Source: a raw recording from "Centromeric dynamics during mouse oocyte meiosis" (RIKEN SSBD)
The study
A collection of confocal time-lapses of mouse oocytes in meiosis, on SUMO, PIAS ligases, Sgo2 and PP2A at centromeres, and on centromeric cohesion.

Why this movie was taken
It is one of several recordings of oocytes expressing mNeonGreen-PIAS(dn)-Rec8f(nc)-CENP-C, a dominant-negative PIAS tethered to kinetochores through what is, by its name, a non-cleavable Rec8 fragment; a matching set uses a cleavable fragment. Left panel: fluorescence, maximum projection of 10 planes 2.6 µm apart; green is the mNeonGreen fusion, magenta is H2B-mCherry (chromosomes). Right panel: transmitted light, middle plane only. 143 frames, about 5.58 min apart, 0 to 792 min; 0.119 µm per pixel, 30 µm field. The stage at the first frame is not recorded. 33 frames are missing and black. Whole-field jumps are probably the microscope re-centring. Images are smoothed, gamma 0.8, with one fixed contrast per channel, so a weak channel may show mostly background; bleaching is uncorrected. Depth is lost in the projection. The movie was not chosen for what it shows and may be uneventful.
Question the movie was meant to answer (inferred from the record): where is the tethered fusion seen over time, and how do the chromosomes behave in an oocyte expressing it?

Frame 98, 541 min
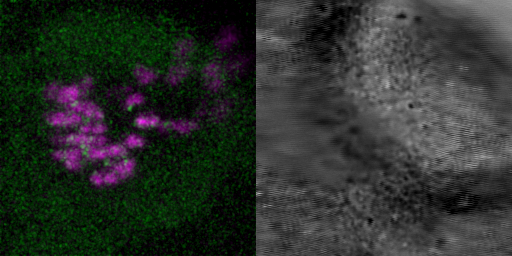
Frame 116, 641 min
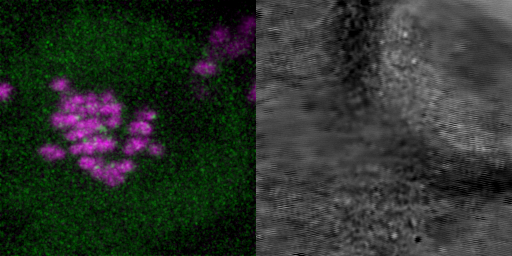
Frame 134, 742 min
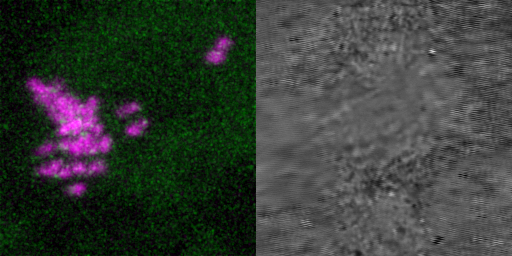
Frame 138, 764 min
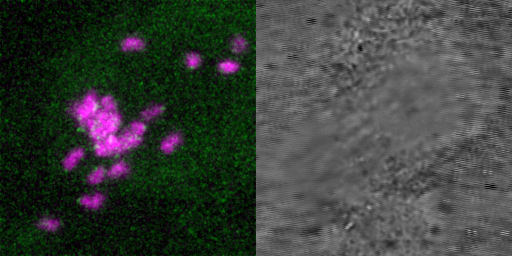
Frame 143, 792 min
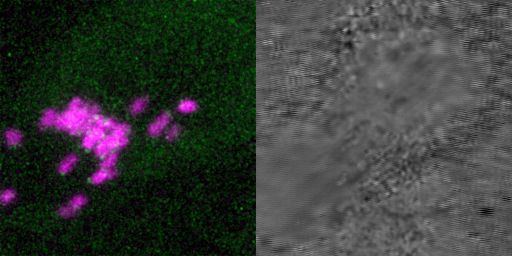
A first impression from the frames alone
Meiosis II chromosomes leave in both directions with centromeres leading, without a synchronous anaphase II. Seen: from 669 to 792 min single H2B bodies lie on both sides of the group. Several within about 10 µm carry one fusion focus at the outer end (e.g. 675, 742, 764 min), and most chromatin stays in the central mass. Known: a lone chromatid cannot biorient and is pulled by its centromere to one pole; intact sister pairs normally stay at the plate in metaphase II arrest. Inference: some sister pairs have probably lost centromeric cohesion, as impaired Sgo2-PP2A protection would predict. Pairs attached to one pole, light damage or a failing spindle are alternatives. Other non-cleavable oocytes reportedly stay mostly grouped, so this may be specific to this oocyte.

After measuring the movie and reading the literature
Small chromosome bodies stray off meiosis II plate
In this one egg, small chromosome bodies, on average well below the size of those seen detached in early meiosis II, leave the plate towards both spindle ends over about three hours; they are probably sisters that came apart early, but their centromere count and the cause are untested, and milder straying occurs in other eggs, including one with the cleavable construct.

What decides the interpretation could not be tested: the movie is a projection, so centromeres per stray cannot be counted, and no PIAS-free tether is in the dataset. Cause and mechanism are therefore untested.

What is seen is clear. In this oocyte, one or two small bodies are detached from the meiosis II group by about 600 min, an hour before the first reader's start. From 669 to 792 min, two to eight lie off the mass, on both sides in 16 of 18 readable frames, while most chromatin stays. The masked polar body does not explain them.

Evidence for lone chromatids: strays are smaller than bodies detached at 87-93 (308-344 against 520 px; H2B share 0.029-0.038 against 0.053), in the same order at three thresholds, and 35 of 56 late strays show one focus. Under 11 µm the brightest focus is outward in 22 and inward in 3 (19 and 3 on repeat, with a perpendicular control of 14 and 12).

Evidence against: sizes overlap, and the later share is 72% of the early one, not half. Fourteen of 56 late strays show two or more foci. Fading foci and recurring bodies weaken the counts and p values. Polarity is absent beyond 11 µm (4 and 7), and in none of four other oocytes do near strays lead with the focus (14 outer, 33 inner together; 1 and 9 in cleavable L18). Mono-attached pairs would lead with centromeres too.

Straying itself recurs in 4 of 5 other movies, including the only dividing cleavable oocyte opened, L18, at 2.3 bodies per frame late on, against 5.1 in L1 and 0.8-1.5 in the other non-cleavable oocytes. The non-cleavable tether is thus not shown to be the cause.

Could processing produce it? Projection can superpose bodies at different depths, merging two or adding a false focus, and smoothing can fuse two foci. Saturation rises late, and 33 frames are missing. None of these would create separate bodies on both sides, but they limit the size, focus and polarity readings.

Premature sister separation, pair by pair, is the best reading, about 0.65; intact pairs about 0.20, spindle failure or light damage about 0.12. Sgo2-PP2A is not tested.

The source is very probably Ding et al. 2018, unread; its title reports the SUMO pathway maintaining centromeric cohesion. The nearest paper opened, PMC9858517, already describes gradual straying of single chromatids from a persisting plate after partial Rec8 loss. Little is left as new.

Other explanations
1. Intact sister pairs, mono-attached or uncongressed, about 0.20. For: size overlap, and two or more foci in 14 of 56 late strays. Against: median size and H2B share below early bodies. Mono-attached pairs would also lead with centromeres, so polarity does not separate this from the best explanation.
2. Failing spindle or light damage as the sole cause, about 0.12; may contribute to any. For: long imaging, no polarity beyond 11 µm, straying in the cleavable oocyte. Against: 78% within 45° of an axis (set by eye), persisting clear zone. No test of dose was possible.
3. Asynchronous anaphase II from spontaneous activation, about 0.02: most chromatin stays in one mass and I saw no second polar body.
4. Polar-body chromatin in projection, about 0.01 for the main effect: masked to frame 127; does not explain left and lower strays.

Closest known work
Nearest opened: PMC9858517 (passages). Partial Rec8 degradation in metaphase II mouse eggs gives gradual sister separation, most single chromatids staying near the equator, some dispersing and often rejoining. Same: gradual straying from a persisting plate by H2B live imaging. Different: Rec8 TRIM-Away, 3 h, 3D volumes, single chromatids established there but not here. Left as new: only that similar straying is seen with a PIAS(dn) tether, which the source paper may already show.
PMC12618256 (opened, passages): REC8 dTAG or TRIM-Away gives up to four single chromatids in 1.5 h, increasing with time.
PMC12436617 (opened, passages): uninhibited separase gives single chromatids; cites Ding 2018.
PMC8629431 (opened, passages): cleaving centromeric REC8 gives single chromatids after meiosis I.
Ding 2018: not opened, unavailable.
PMC5454377 (search abstract only): premature sister separation in meiosis II with age.

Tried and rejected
Centromere-leading as a general feature: rejected, 0 of 4 other movies. Foci per body as proof of single chromatids: not accepted, because foci fade and counts were mixed. Pairing of left and right bodies by height at frame 121: no null available, frame 120 black. Tracking single bodies: black frames and re-centring prevent it; an apparent crossing from right to left at 613-619 min may be two bodies. Stray rate between tethers: only one cleavable oocyte opened had divided. An earlier version of this report said 15 of 17 frames were two-sided; a recount of a check gives 16 of 18.

